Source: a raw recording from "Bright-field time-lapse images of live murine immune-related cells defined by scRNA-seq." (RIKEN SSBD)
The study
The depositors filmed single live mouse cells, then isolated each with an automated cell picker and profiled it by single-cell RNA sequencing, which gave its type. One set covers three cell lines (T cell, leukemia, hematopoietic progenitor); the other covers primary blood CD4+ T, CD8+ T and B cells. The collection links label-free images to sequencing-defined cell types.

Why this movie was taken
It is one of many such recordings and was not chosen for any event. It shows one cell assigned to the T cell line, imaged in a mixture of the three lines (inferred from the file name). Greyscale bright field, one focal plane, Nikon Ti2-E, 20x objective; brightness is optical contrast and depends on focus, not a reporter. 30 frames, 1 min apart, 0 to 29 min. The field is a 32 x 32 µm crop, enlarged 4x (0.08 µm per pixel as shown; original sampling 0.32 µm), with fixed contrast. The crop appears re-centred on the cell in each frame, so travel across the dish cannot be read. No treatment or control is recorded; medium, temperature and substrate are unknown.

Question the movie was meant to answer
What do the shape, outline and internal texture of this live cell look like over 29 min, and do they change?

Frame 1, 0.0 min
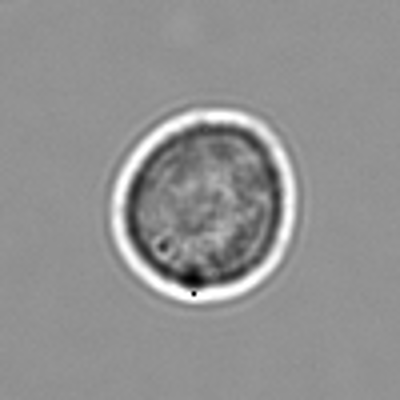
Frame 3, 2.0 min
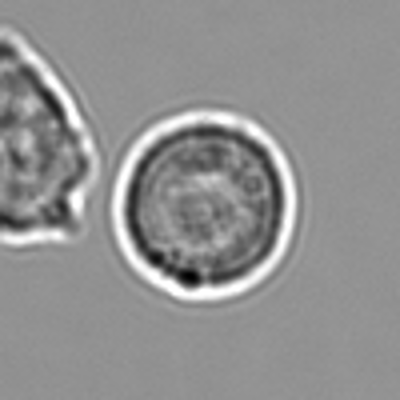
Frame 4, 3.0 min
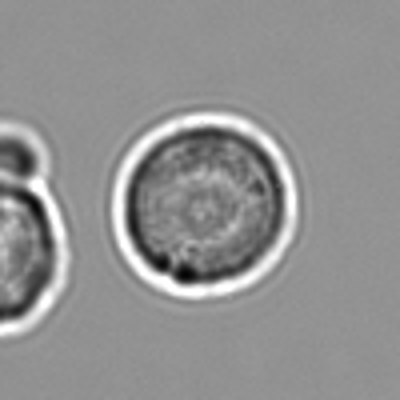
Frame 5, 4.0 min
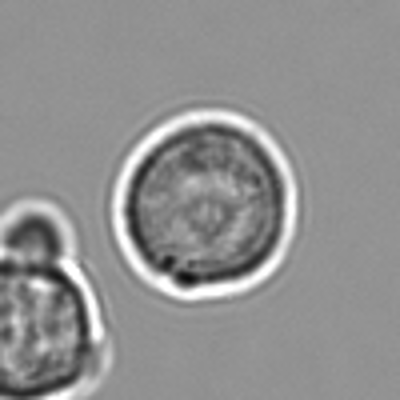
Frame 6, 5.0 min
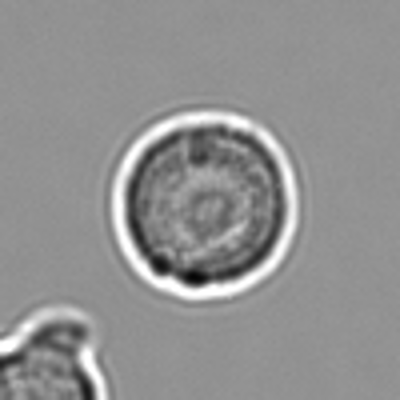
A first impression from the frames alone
A round, unpolarised cell seems to hold its orientation for about 24 min, then turns. Frames: until 24 min the larger marginal body stays at one pole, within an arc I estimate by eye at about 25 to 30 degrees, and excursions such as 9 to 11 min are mostly undone. It then moves about 50 degrees in 4 min. Established physics: a free sphere 13 µm across in water at 37 °C should turn by roughly 15 to 20 degrees rms per minute about the vertical axis, and drift without limit. A range this bounded over 24 min is narrower than free rotation predicts. Inference: the cell may be held by a weak adhesion or tether that slips or releases after 24 min, although it looks like a non-adherent sphere. In that case the 26 to 27 min step could be thermal turning and need no motor. Viscosity and temperature are unknown, and the body is not a proven rigid mark.

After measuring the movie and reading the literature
Round immune cell barely rotates, then turns
In one movie, a round mouse T-line cell turned much less than a loose ball its size should in water, kept roughly one heading for about 24 minutes, and then turned by about 30 degrees; light sticking to the dish would explain this but was not tested.

The claims that matter most are untested: no contact with the dish was imaged, travel is hidden by the crop, and medium, temperature and substrate are unrecorded. What follows is one cell.

The first reader's angles hold up. The dense marginal body stays within 31 degrees for frames 1-25, stepping 6.3 degrees rms per minute, then moves 45 degrees clockwise by frame 30. It is not a proven rigid mark: its partner drifts relative to it.

Interior texture, with the body excluded, was therefore tested on its own. With off-centre shading removed, it keeps its heading within about 6 degrees from frame 13 to 25, and is turned about 30 to 35 degrees clockwise in frames 28-30, above mirror-image nulls. An interior dot turns the same way. So the cell, not only the body, probably turned. The evidence is uneven. Frames 9-12 against 13-16 fail the null, raw texture from the first frames suggests up to 30 degrees the other way, frame 25 alone does not show the turn, and the largest body step is not shared by dot or texture. Tilt out of plane is not excluded.

The physics in the note is sound. A free sphere this size in water should turn 14 to 20 degrees per minute, and would stay within 31 degrees for 25 frames in fewer than 1 in 2000 runs. But the data show slow turning rather than confinement: a random walk with the cell's own step size is that narrow in 23 per cent of runs. Release at 24 minutes is not shown; thermal turning, slip and active turning all fit the late change.

Of five other movies, two have a mark that keeps its heading within 51 degrees for the half hour, and texture supports this in only one, narrowly. Neither shows a late turn. So slow turning may be common in this set, but the count is too small to say so.

Weak contact with the dish is the likeliest reading, at about even odds. A medium 5 to 9 times more viscous than water would match the steps without adhesion; a neighbour crossing the crop and long protrusions in another cell argue against it only softly.

Adhesion-limited rotation of leukemia cells under flow is known (PMC5349612), as are reversible tethers on bacteria (PMC5491521). What is left is a passive example with the cause inferred. Uncropped tracks, interference reflection and a passivated dish would decide.

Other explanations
1. Viscous medium, about 20 per cent. 5 to 9 times water would give the observed steps, with no adhesion. Against: a neighbour crosses the crop in about 5 min while changing shape (supplied frames 2-6; it may be self-propelled), plate7_45 throws long protrusions, and a 28 deg step would be about 1e-5, although that step is partly body motion, which weakens this last point.
2. Marginal body migrating, cell not turning, about 12 per cent as the whole story. For: the -28 deg step is unshared, the body moves 10-15 deg more than the texture, frame 25 alone shows no texture turn. Against: grouped texture and dot turn the same way. Probably part of the motion.
3. Out-of-plane tilt, about 12 per cent. The dot moves from r 0.42 to 0.71 over frames 25-30 and flips from bright to dark between frames 24 and 25. One focal plane cannot exclude it.
4. Artefact of crop, averaging or optics, about 6 per cent. Re-centring shifts but does not rotate. Fixed shading favours zero turn, so it could feign a hold in texture, but not the body's. Averaging over pairs could hide single-frame swings, and single pairs do scatter.
Thermal turning after a release fits the size of the late turn and is not distinguished from slip or active turning.

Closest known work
Nearest: PMC5349612 (passages opened). Intracellular spots give the rotation angle of HL-60 leukemia cells rolling on P-selectin, and angular speed maps patchy adhesion. Same: marks inside a leukocyte-line cell report rotation governed by adhesion. Differs: flow, rolling, seconds, known ligand. Left as new: only a passive, no-flow example of slow heading change over 29 min, with adhesion inferred.
PMC5491521 (passages opened): bacteria on glass show confined Brownian motion from several reversible tethers that detach and re-attach. Differs: bacteria, nanometre translation, no rotation.
PMC3236752 (passages opened): driven magnetic rotation of suspended HeLa cells reports shape change.
PMC10036606 (abstract only): T cells make many small microvillar contacts; a possible basis only.

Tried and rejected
Summing frame-to-frame texture rotation gives +70 deg over frames 1-25, opposite in sign to the body's slow drift; a few poor matches dominate it, so it was not used as an angle. All-pair synchronisation jumped between solutions and did not correlate with the body (r -0.08 to -0.25). Both count against a clean texture-based hold in the first 12 min. Automatic dot tracking failed and was replaced by hand seeds. First landmark searches in the other movies were wrong on inspection and redone. Outline long axis: amplitude mostly 1-5 per cent of radius, too weak. Halo fill failed in 3 frames, replaced by a radial outline.

